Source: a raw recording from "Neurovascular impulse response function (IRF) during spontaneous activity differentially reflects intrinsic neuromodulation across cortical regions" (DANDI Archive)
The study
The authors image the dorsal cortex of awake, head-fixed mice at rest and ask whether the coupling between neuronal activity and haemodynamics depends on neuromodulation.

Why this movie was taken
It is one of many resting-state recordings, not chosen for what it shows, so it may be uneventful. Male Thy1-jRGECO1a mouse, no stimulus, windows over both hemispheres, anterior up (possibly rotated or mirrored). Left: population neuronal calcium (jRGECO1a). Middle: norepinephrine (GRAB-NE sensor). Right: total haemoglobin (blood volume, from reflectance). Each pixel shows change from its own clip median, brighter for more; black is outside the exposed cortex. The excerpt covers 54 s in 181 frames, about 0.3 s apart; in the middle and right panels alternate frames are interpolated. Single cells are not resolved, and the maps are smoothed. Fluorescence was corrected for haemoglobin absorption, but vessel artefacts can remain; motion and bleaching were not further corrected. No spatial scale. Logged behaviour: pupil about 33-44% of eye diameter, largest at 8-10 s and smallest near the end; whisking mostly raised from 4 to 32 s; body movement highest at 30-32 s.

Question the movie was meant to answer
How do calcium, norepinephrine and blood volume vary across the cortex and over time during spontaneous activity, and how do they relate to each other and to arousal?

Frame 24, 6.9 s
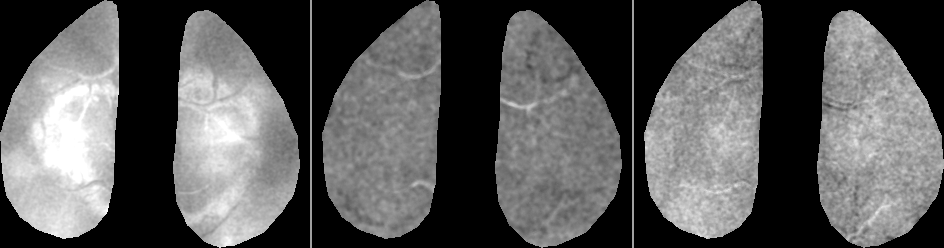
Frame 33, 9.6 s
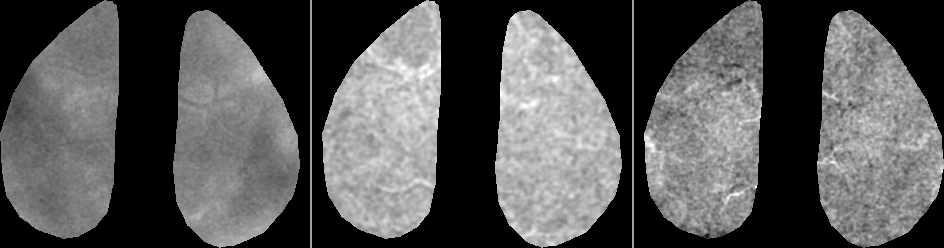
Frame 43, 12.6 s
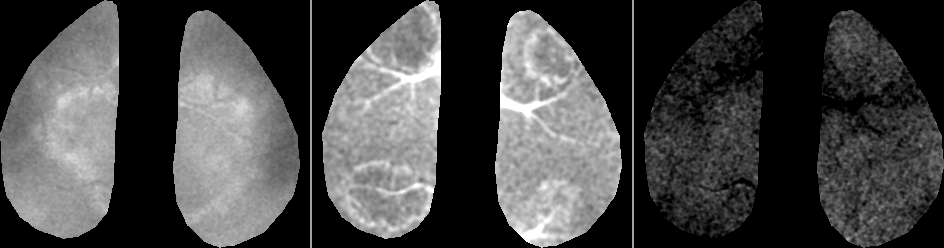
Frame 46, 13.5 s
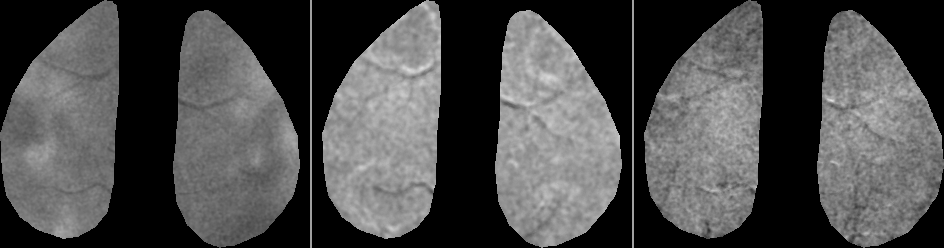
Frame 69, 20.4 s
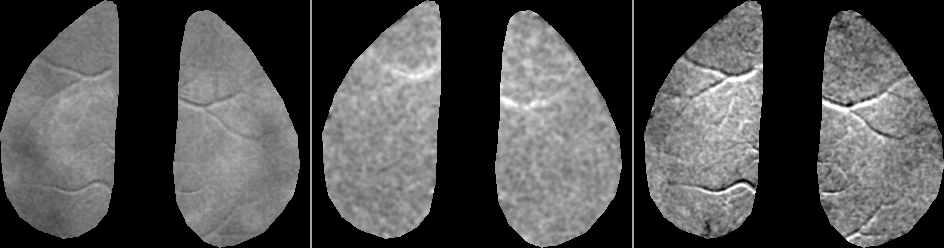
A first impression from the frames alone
A small disc of cortex enclosed by the arc behaves as its own unit and sometimes opposes the surrounding rim. Seen: the arc is a C-shaped rim around a small disc at nearly the same place each time. The disc is less active than its rim during bursts (6.9, 9.0, 30.6, 31.5, 48.6 s), and a faint closed ring outlines it at 20.4 s. At 44.1 s the disc is raised while the rim is low, and at 44.7 s it is spared by a deep low that follows the rim. At 46.2 s the rim is raised around a low centre. At 52.2 and 54.0 s small low spots lie at or near the disc. Inference: lower gain in the disc could explain the bursts and the sparing at 44.7 s, but not a disc that is low while its rim is not. Two adjoining body-part fields, or a core held down by its neighbours, would fit better. The notes treat the arc as one network and do not describe this core. The 54.0 s spot lies slightly more anterior, so its identity is less certain.

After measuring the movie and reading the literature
A quieter cortical patch beside a stronger arc
In one recording of one mouse, a small patch of cortex rose and fell almost in step with the curved strip beside it but less strongly, and only occasionally went its own way by a small amount.

Two tests that would settle this cannot be run here: there is no atlas or stimulus map, and no baseline fluorescence. One test that could be run came out against it: in the same mouse's other recording the patch was weaker than the arc in only 9 of 38 bursts.

Within this clip the pattern is real. The left mid-cortex repeatedly lights up as a C-shaped arc around a less active patch. Using an arc drawn from first-half bursts, the patch was below it in 18 of 19 unclipped bursts, and in all nine second-half bursts, three of them partly clipped. In quiet moments the arc often falls further: at 44.1 and 44.7 s it reaches -2.1 and -3.1% while the patch is at -0.3 and -1.0%.

Opposition is mostly absent. Patch and arc correlate at 0.94, or 0.76 after removing the hemispheric mean. They lie clearly on opposite sides of the clip median in 0 of 162 unclipped frames and of the hemispheric mean in 5, the patch being the higher in 4.

Lower gain explains most of the difference. It does not predict the 9 of 88 low frames in which the patch lies more than 0.5% below the arc, including 46.2 s. The 54.0 s case is slight, a gap of 0.3%. The departures exceed pixel noise and are not explained by motion, GRAB or haemoglobin differences (3%).

The patch is not a closed disc. Its correlated territory runs further back, with borders in front and at the sides, one partly along a vessel. The outline recurs at the same place in the mouse's other recording, but in three other mice the patches were no more reproducible than random seeds. Equal discs elsewhere depart from their surrounds about as much (78th percentile).

Could processing make it? Smoothing of about 1 px is much smaller than the patch. Subtracting each pixel's clip median can move values across zero, so sign claims depend on the excerpt; correlation and slope do not. Clipping shrinks burst differences. Local-mean subtraction makes patches from most seeds, so the seed map alone proves little. Taking every third calcium frame could alias fast pulsation into single-frame departures; this was not tested.

I favour adjoining fields with a common drive (65%), probably somatosensory by position. The cause is untested, and the count is one recording of one mouse. The nearest paper opened, PMC7179949, already separates correlated neighbouring limb regions; only this local arrangement is left as new. The record does not mention it, and the source paper was not found.

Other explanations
1. One network with lower gain in the disc. FOR: explains about 88% of disc variance with the arc (98% with a circular rim), the burst deficit and 31 of 88 low frames. AGAINST: 9 of 88 low frames go the other way, the residual is reproducible across half-discs. As the whole account 0.20.
2. Core held down by its neighbours. FOR: disc low while the arc is near or above baseline at 155 and 175. AGAINST: correlation stays positive, disc rises in bursts, and of the 5 frames opposed about the hemispheric mean the disc is the higher in 4. Inhibition cannot be seen in this signal. 0.05.
3. Vessel, motion or haemoglobin artefact. FOR: vessel along the medial edge, high Hb vessel scores in front. AGAINST: motion, GRAB and Hb differences explain 3%; the lateral edge has no clear vessel. Could sharpen the outline; as the whole account 0.07.
4. Uneven indicator or opacity. FOR: could give a constant gain difference; baseline fluorescence is not in the movie, so untested. AGAINST: slope 1.03 in the same mouse's other recording (although time between recordings and optical change are unknown) and two-way departures. 0.03.

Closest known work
NEAREST OPENED: PMC7179949 (passages), LocaNMF of mouse widefield calcium: separates regions including upper and lower limb S1 into components that may be correlated in time. Same: neighbouring fields, correlated but separable. Differs: does not describe, in the passages read, a patch weaker than an adjoining strip. What is left as new is only that local arrangement, seen in one recording.
PMC3290658 (opened, passages): rat S1 body-part islands separated by narrow weakly staining bands. Same: adjoining fields with borders. Differs: histology and electrophysiology.
PMC5328594 (opened, passages): mouse mesoscale calcium with hindlimb, forelimb, trunk and barrel S1 as separate regions. Same: method and regional separation. Differs: spike-triggered maps, no such patch in the passages read.
PMC10097678 (opened, passages): forelimb S1 mapped with widefield calcium; notes transitional and dysgranular zones next to it. Same: a candidate anatomy. Differs: stimulus evoked.
PMC9243138 (not opened, abstract): dysgranular and barrel cortex differ in nociceptive and tactile responses.
PMC6814845 (not opened, abstract): hindlimb nerve ligation, mesoscale evoked and spontaneous activity.

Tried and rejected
- ICA, 20 components: none isolates the disc.
- Lag and rectified models: deviant frames remain.
- Motion/GRAB/Hb regression: 3%.
- Mirror disc opposite: local correlation 0.20 (main) and 0.49 (other recording), hand-placed mirror point; the disc residual spreads over a broad opposite field.
- Visual impression in a check of matching patches in other mice: withdrawn after the seed null.
- A check called all test bursts unclipped by a looser, wider-area test; corrected with a check and rerun in a check.
- Not run: atlas registration, stimulus maps and baseline fluorescence (no data supplied); link to behaviour (2 s bins too coarse for single-frame departures).

